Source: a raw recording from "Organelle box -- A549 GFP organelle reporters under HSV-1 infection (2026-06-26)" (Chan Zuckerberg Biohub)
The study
Live A549 human lung adenocarcinoma cells, each well carrying one GFP-tagged organelle marker, were left uninfected or given mCherry-tagged herpes simplex virus 1 (HSV-1) at MOI 3 and imaged by spinning-disk confocal.

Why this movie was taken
It is one field of many (32 infected fields in wells B1 and C1, 9 uninfected in A1, for this marker), collected to follow organelle reporters with and without virus; it was not chosen for what it shows. This is an infected field, well C1. Top left: GFP-NPM1, a nucleolus marker, maximum projection that may not span the cells' whole depth. Top right: label-free phase, one plane. Bottom left: the virus's mCherry, which fills infected cells, one plane. Bottom right: Hoechst (DNA), one plane. 0.352 µm per pixel. Seven frames, at 0, 3, 6, 9, 12, 15 and 18 h after virus was added; cells can move, divide or detach unseen between frames. Contrast is fixed, gamma 0.7; the brightest parts can saturate. No correction for bleaching, drift or focus. Fields of one well may overlap.

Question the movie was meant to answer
Do the NPM1 signal, DNA stain, viral mCherry and cell shape change over 18 h after HSV-1 is added, and if so when and in which cells?

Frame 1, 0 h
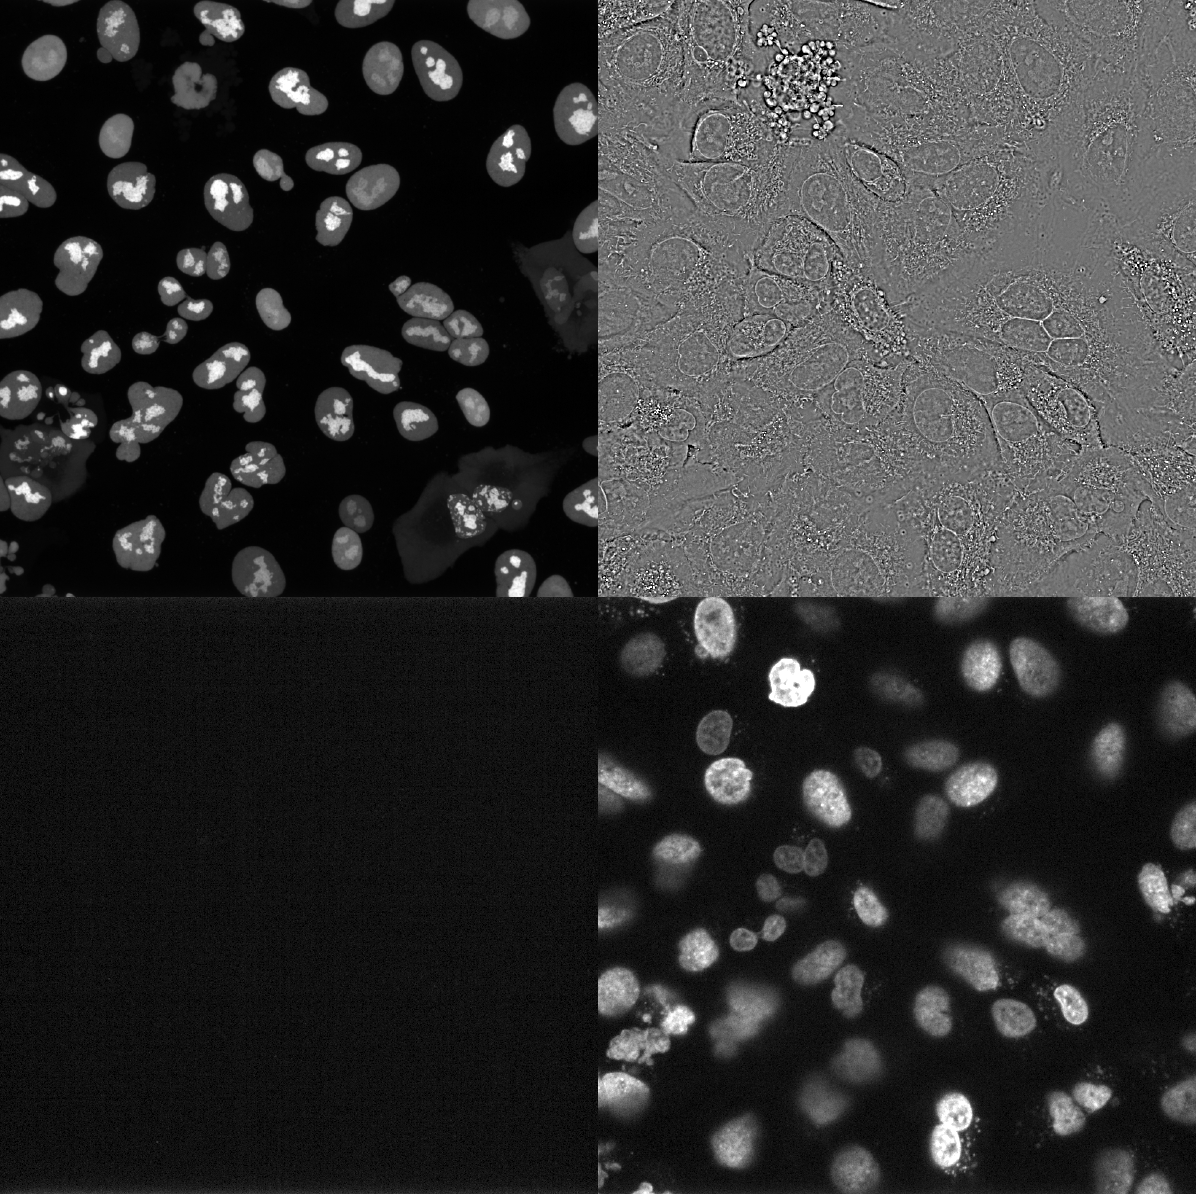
These A549 cells make ribosomes in their nucleoli, where NPM1 concentrates in the outer granular component by weak multivalent binding to rRNA and proteins and also exchanges with a nucleoplasmic pool. GFP-NPM1 therefore reports whether that condensate holds together. HSV-1 delivers its genome into the same nuclei, and in other work its replication compartments expand and push host chromatin to the rim (PMC6832731), while nucleolar proteins including NPM1 redistribute (PMC3019417). The experiment tests whether and when that happens here, with viral mCherry showing which cells express viral genes.

At 0 h no cell has detectable mCherry, as expected before viral expression; this does not tell us which cells have taken up virus. Most nuclei hold bright, irregular nucleoli over a dimmer nucleoplasm, and the flat cells adhere in a fairly continuous sheet. The population is already mixed, though. Several nuclei carry almost uniform NPM1, and some cells have clustered, lobed or very small nuclei, probably from earlier division errors. One blebbing cell near the top has condensed DNA and weak NPM1, consistent with apoptosis. A few cells show fragmented nucleoli and NPM1 in the cytoplasm. Daughter pairs in uninfected fields look the same just after division, so most of these, including two adjacent nuclei at lower right, are probably rebuilding nucleoli after mitosis; a granular one at the right edge with broken-up DNA could be damaged. All these states precede mCherry, so similar ones later cannot automatically be blamed on virus.

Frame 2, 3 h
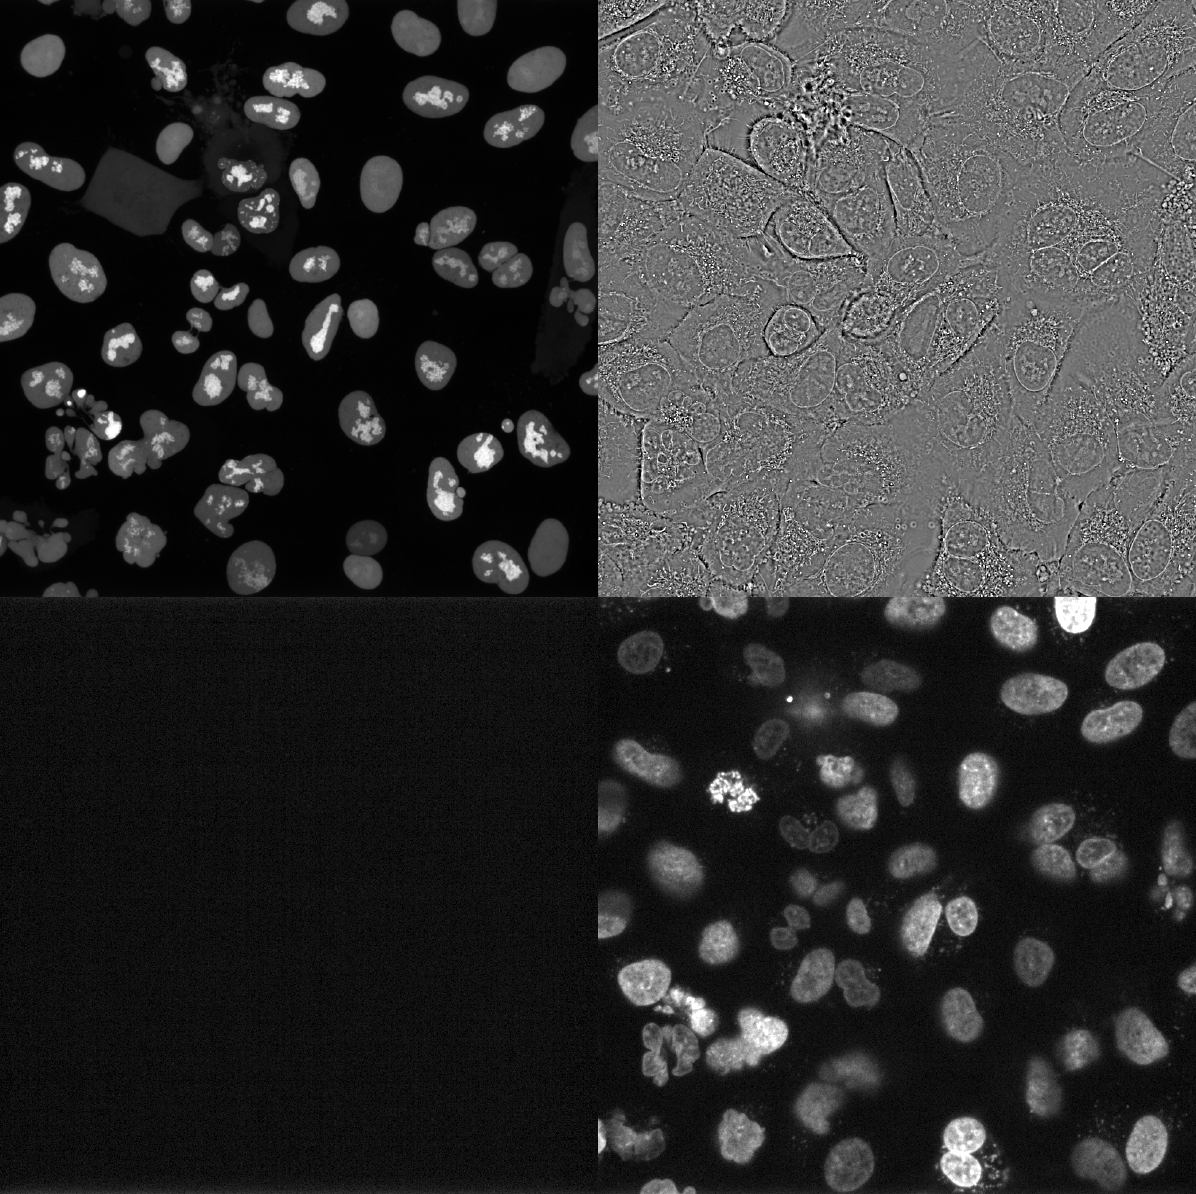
Viral gene expression is still undetectable at 3 h, since no cell shows mCherry, and most nuclei keep bright nucleoli. The clearest new event is host mitosis: one flat cell at upper left has its DNA condensed into bright clumps, while GFP-NPM1 has spread evenly through the whole cell. This fits prometaphase, when the nuclear envelope has opened and, in other work, CDK1 phosphorylation and rRNA synthesis shutdown dissolve the nucleolus. Its poor rounding is not itself abnormal, because dividing cells in uninfected fields can stay as flat and angular; the widely scattered clumps could still mean a faulty division, and dying chromatin is possible.

Just beside it, two adjacent cells have newly acquired faint cytoplasmic NPM1 and broken-up nucleoli, so they are probably daughters of a division completed since 0 h. The lobed 0 h cell at lower left has lost its cytoplasmic signal and holds NPM1 in nuclear lobes, as expected of a cell leaving a faulty mitosis.

Nuclei with nearly uniform NPM1 remain, without mCherry, so diffuse NPM1 alone cannot mark infection. The apoptotic cell has collapsed to debris, its condensed DNA largely gone from the plane.

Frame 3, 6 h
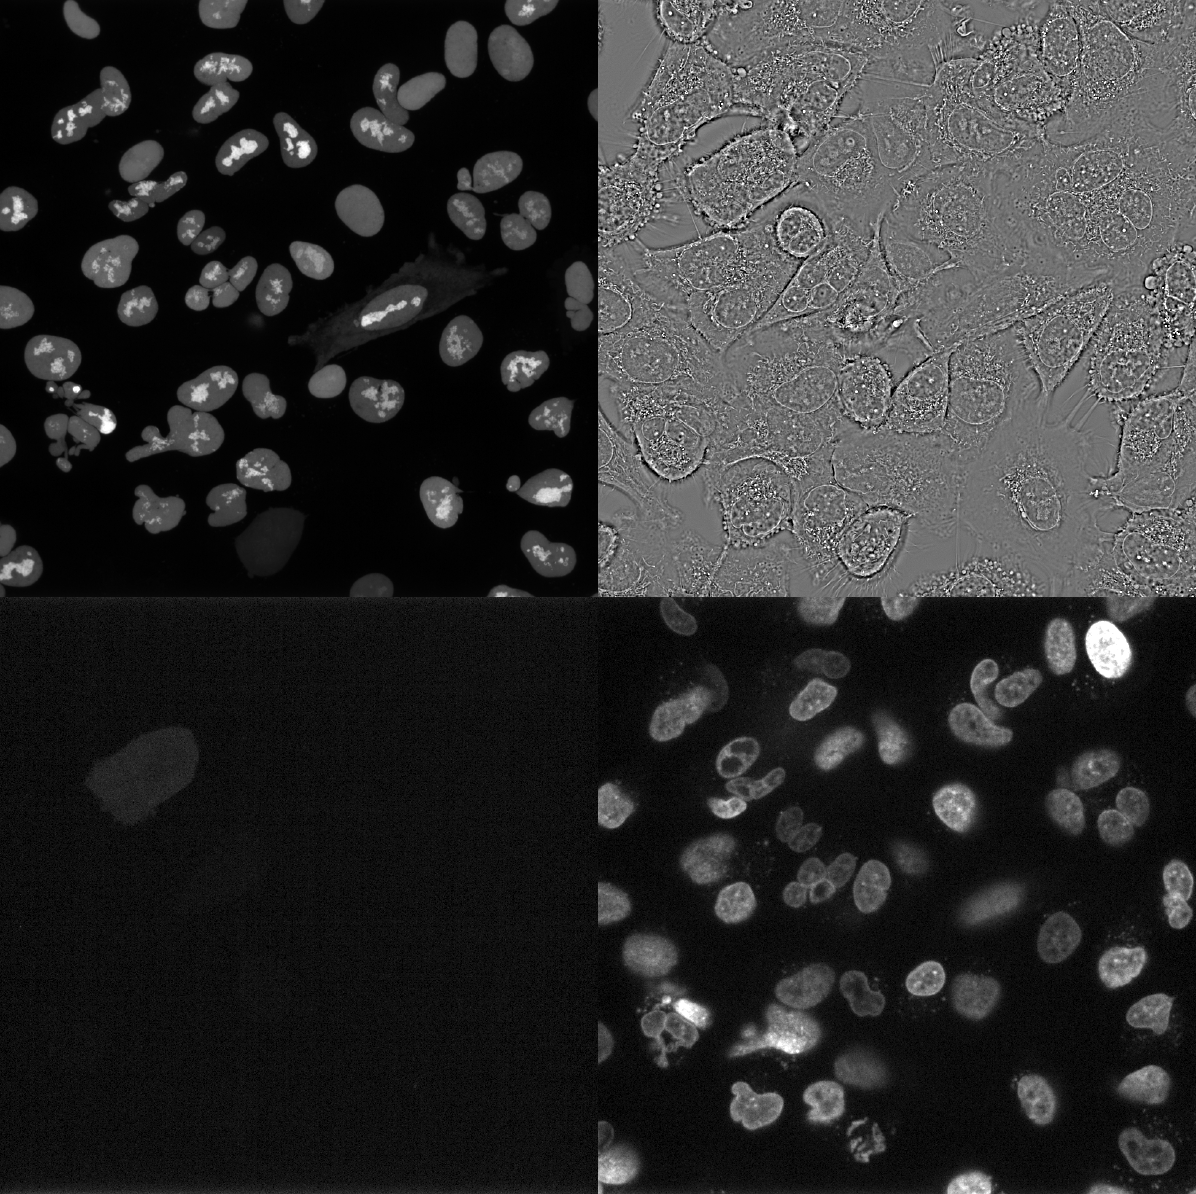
Viral gene expression has become clear in one cell between 3 and 6 h: weak mCherry fills a flat cell at upper left. At least two more cells sit just above background. One of these, below centre, already has chromatin pressed toward the nuclear rim while its NPM1 is still clumped, so in this cell chromatin moves before the nucleolus disperses. Inside the clearly positive outline, one nucleus has large DNA-poor holes but almost even NPM1. Nucleoli large enough to make such holes should be NPM1-bright, so these may be viral replication compartments displacing chromatin, though a single DNA plane cannot exclude envelope folds. That NPM1 pattern is not clearly viral, because a similar uniform nucleus lay just outside the mitotic cell at 3 h and may have been brought in by overlap or fusion. Smaller nuclei within the outline keep nucleolar NPM1.

The cell occupies the place of the 3 h mitotic cell. If it is that cell, it probably left mitosis undivided and multinucleate, arguing against dying chromatin.

Near the bottom, another mCherry-negative cell has rounded, with condensed chromosomes and NPM1 throughout, consistent with prometaphase. An elongated mCherry-negative cell has gained faint cytoplasmic NPM1. Many cells are retracting, and nuclear GFP-NPM1 averages about a quarter dimmer than at 0 h. Most lack mCherry, but over the same hours uninfected fields close their gaps and dim by at most about 13%, so an effect of virus exposure, perhaps infection below reporter detection, is likelier than motility or bleaching.

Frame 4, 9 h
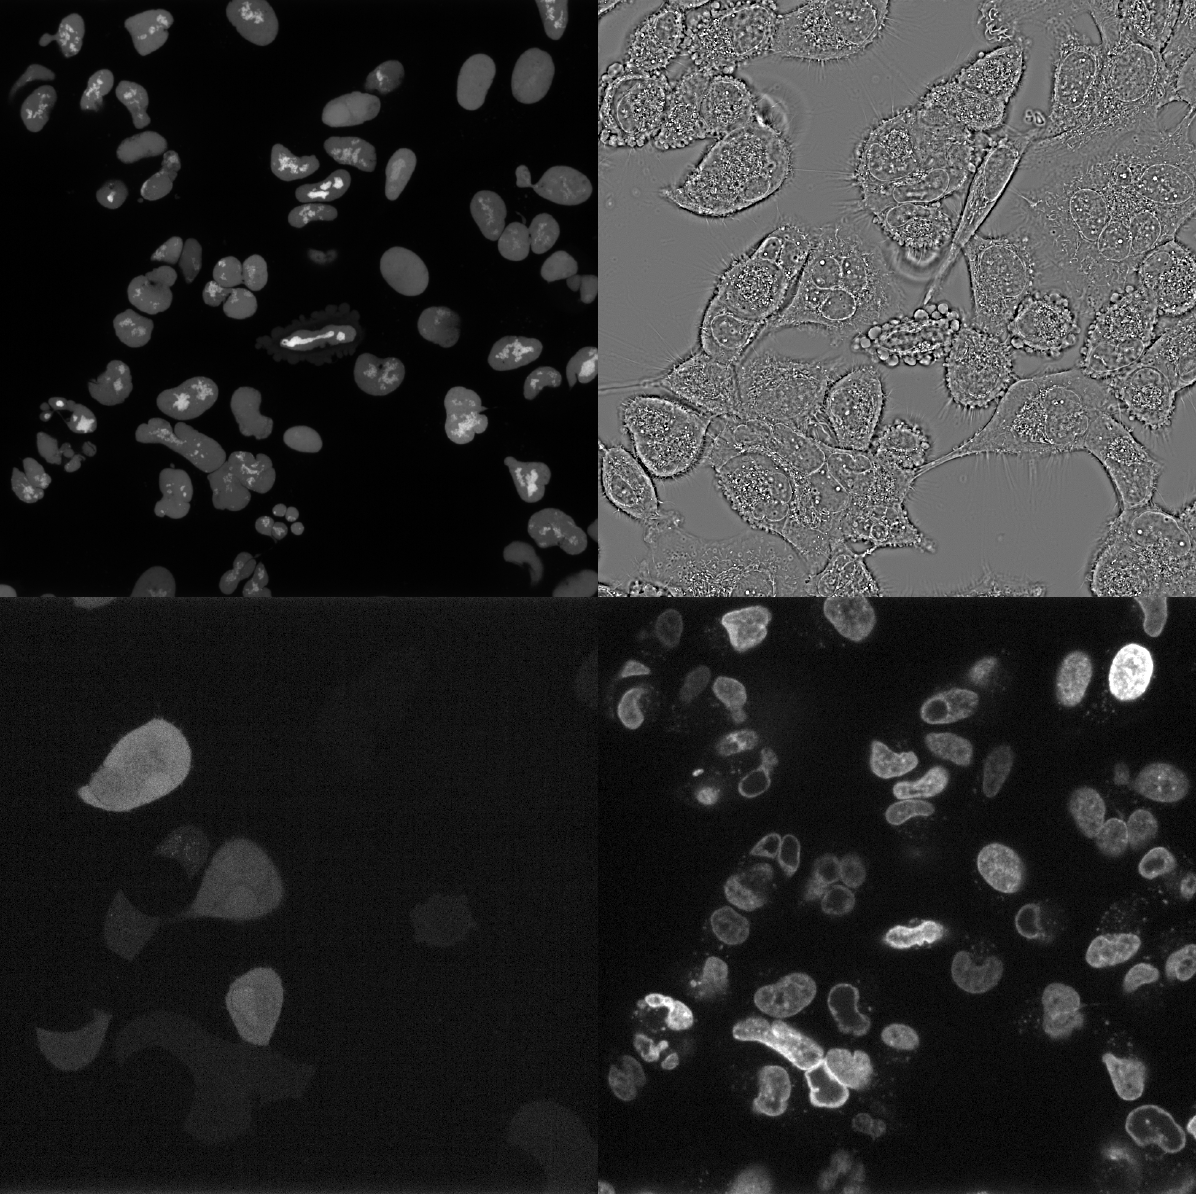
Viral gene expression has spread to at least ten cells, at unequal levels, so infection is advancing asynchronously. In other work mCherry onset differs by more than 3 h between cells, and synchronising genome entry into the nucleus does not remove the spread (PMC5671993), so events inside each nucleus probably matter as well as dose. The first positive cell has brightened strongly and contracted to a teardrop. Retraction is now general enough to leave roughly a sixth of the field bare, and many cells bleb, including mCherry-negative ones.

Nuclear remodelling now tracks mCherry in several cells. Below centre-left, a bright mCherry cell has its DNA, already marginal at 6 h, pressed into a thinner rim, and its NPM1, clumped at 6 h, is almost even. This supports my replication-compartment reading, since a nucleolus that large would be NPM1-bright. A faint mCherry cell just below also holds a hollow, evenly NPM1-filled nucleus, so chromatin can marginate while reporter is still low. The two changes are not locked together: a rimmed nucleus at lower right, in another faint cell, keeps nucleolar NPM1.

The diffuse-NPM1 nuclei at upper right remain mCherry-negative with ordinary chromatin. The elongated cell with cytoplasmic NPM1 has probably become the blebbing, mCherry-negative one, with denser DNA but an intact nucleolus, suggesting stress or early death. The 6 h mitotic cell probably exited as the nearby cluster of micronuclei.

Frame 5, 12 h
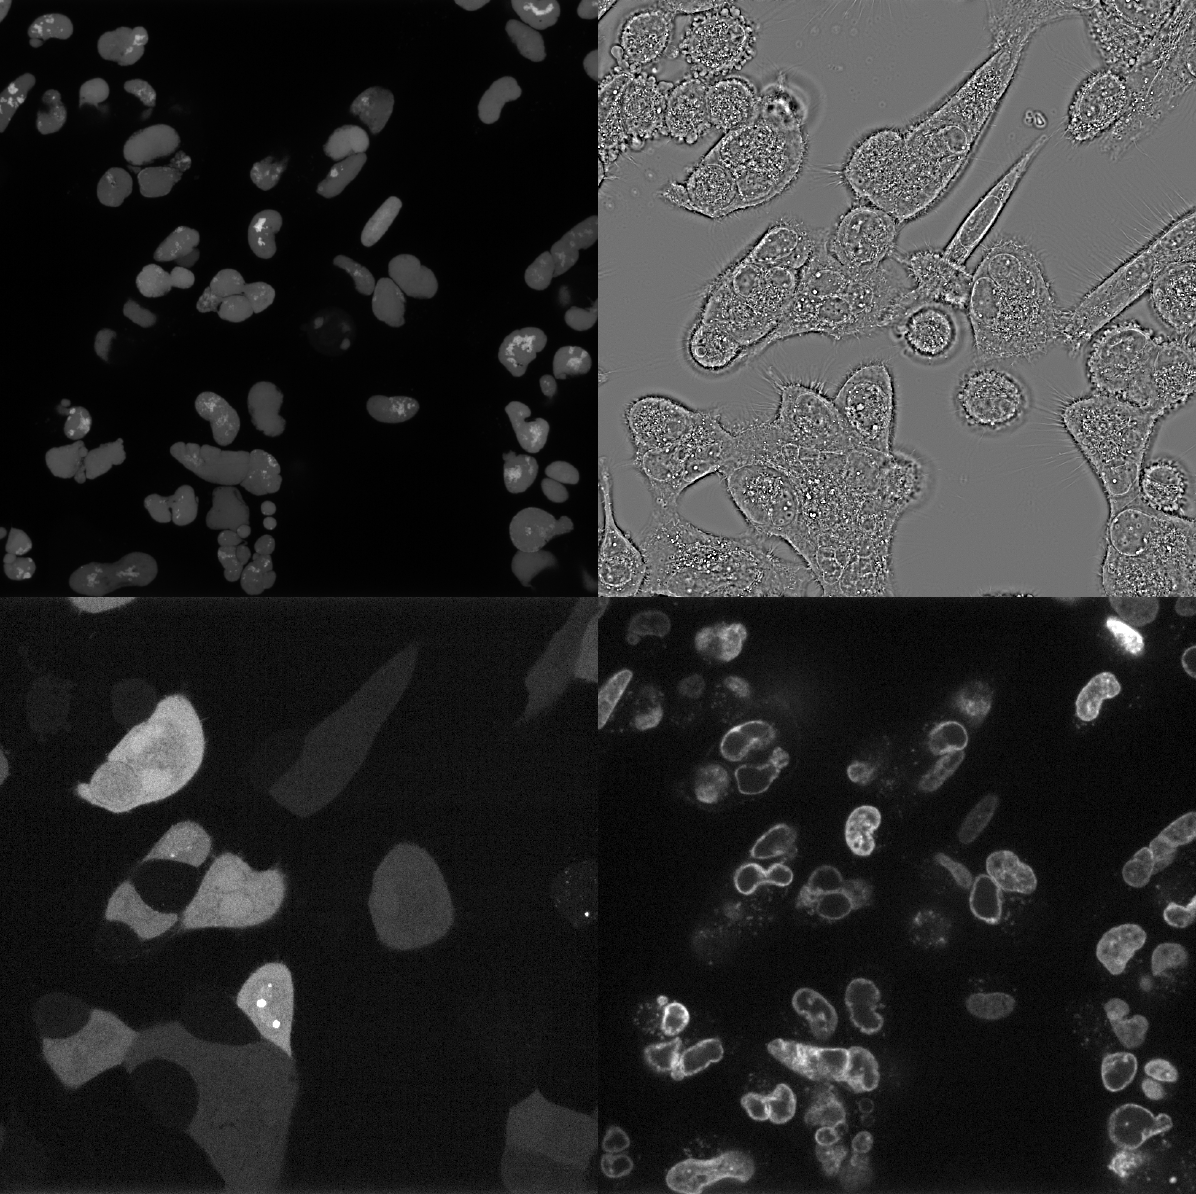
Viral infection is now reorganising nuclei in many cells: mCherry has brightened in most positive cells, and new ones have appeared, including faint rounded cells at upper left. Thin DNA rims around DNA-poor interiors are much commoner, often with near-even NPM1, and occur about as often in nuclei without detectable mCherry as in positive ones, so margination often precedes the reporter. In the first positive cell, two of three nuclei have enlarged and the smallest has lost most of its nucleolar clumps, so remodelling reaches its nuclei at different times. Expanding replication compartments probably displace chromatin, while altered rRNA synthesis or viral proteins release NPM1; in other work viral UL24 alone can redistribute it (PMC3019417).

At lower left, where phase showed separate cells at 6 h, one nearly even mCherry level now spans at least five nuclei, so these cells have probably fused. At left, a cell with no clear mCherry, between two positive areas, has a newly hollow nucleus with almost even NPM1; low or absent reporter expression could explain that. By contrast, a mCherry-negative kidney-shaped nucleus above centre keeps unmarginated chromatin and a bright nucleolus. Below centre, bright mCherry foci overlie one hollow nucleus, possibly protein aggregates.

The blebbing mCherry-negative cell has probably become the nearby rounded one, with weak NPM1 and sparse in-plane DNA. That could mean death, or a nucleus lifted mostly out of the imaged planes as the cell rounded. Bare areas have widened to about a quarter of the field, but many infected cells remain attached.

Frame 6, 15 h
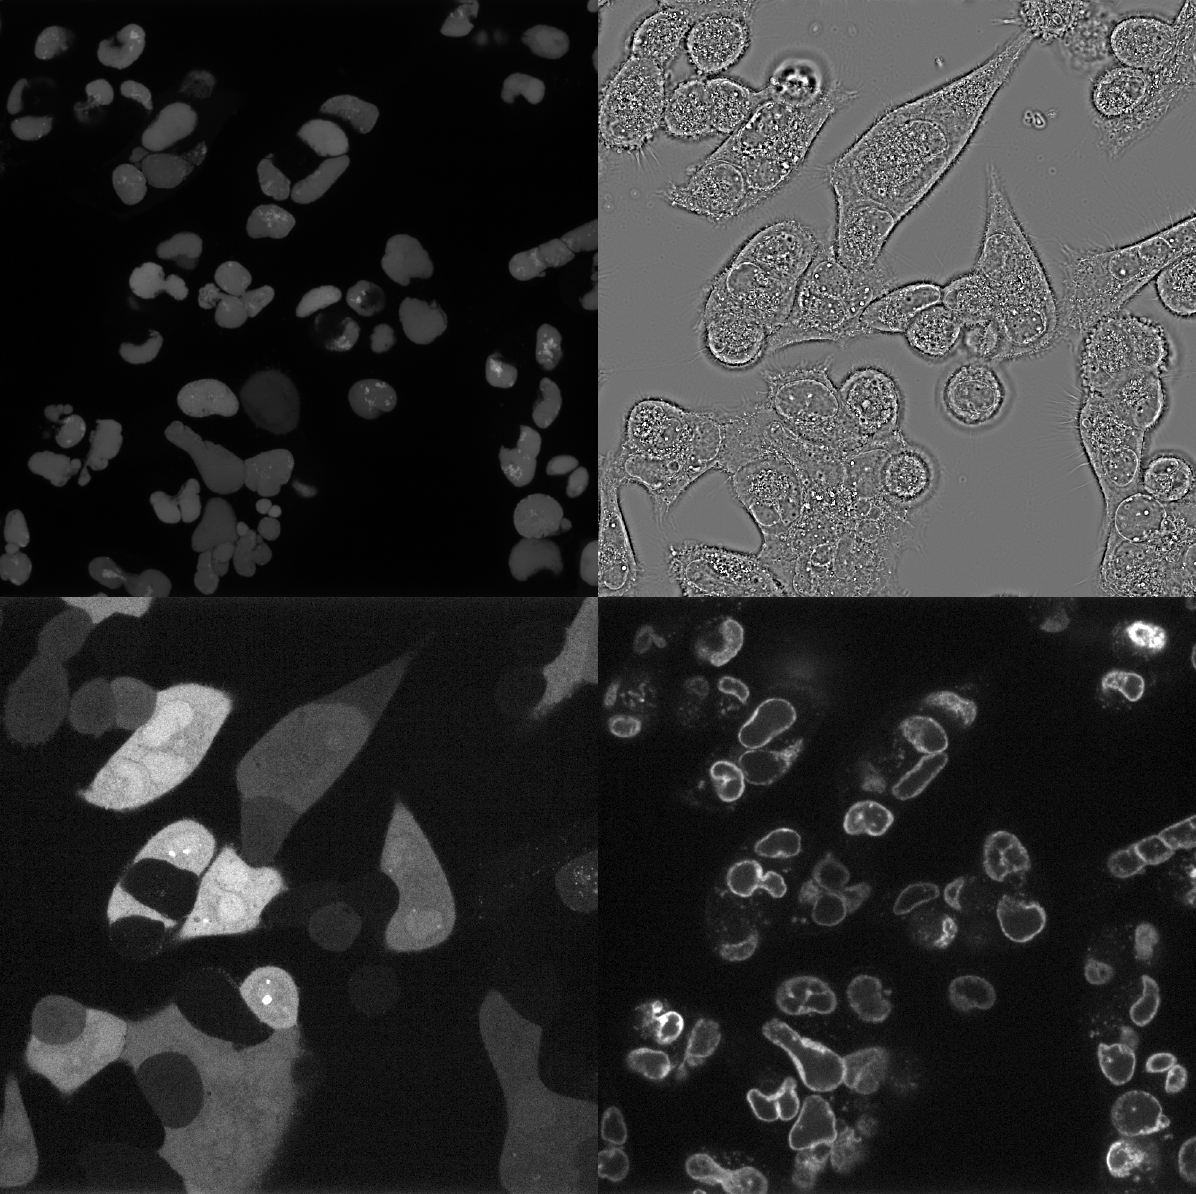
Infection has now reached most of the field, and nucleolar NPM1 is lost or reduced to flecks in most nuclei. Cells already positive have brightened, including the rounded cells at upper left, which were barely positive at 12 h. The kidney-shaped nucleus that was my uninfected contrast has joined them: its cell is faintly positive, its chromatin has moved toward the rim, and its nucleolus has dispersed to small flecks. Remodelling can therefore advance within 3 h, while mCherry is still low. The rounded cell that had seemed to be dying at 12 h again shows a nucleus with DNA and NPM1 and is now weakly mCherry-positive, so it had probably rounded rather than died.

In the brightest cells, mCherry is modestly stronger in the hollow nuclei than in the cytoplasm, as in two cells since 9 h, probably because a chromatin-poor nucleus leaves this soluble protein more volume than organelle-filled cytoplasm. The cell with bright foci has rounded up, and its GFP-NPM1, confined to the nucleus at 12 h, now faintly fills the cell. Its DNA remains in a nuclear outline rather than chromosomes, so a leaking envelope or NPM1 export is likelier than mitosis. The first positive cell shows a weaker trace of cytoplasmic NPM1, absent from equally bright mCherry neighbours, so bleed-through does not explain it.

The mCherry-dark cell at left keeps its hollow nucleus, so delayed reporter alone explains it less well. A few nuclei at right retain clumped NPM1.

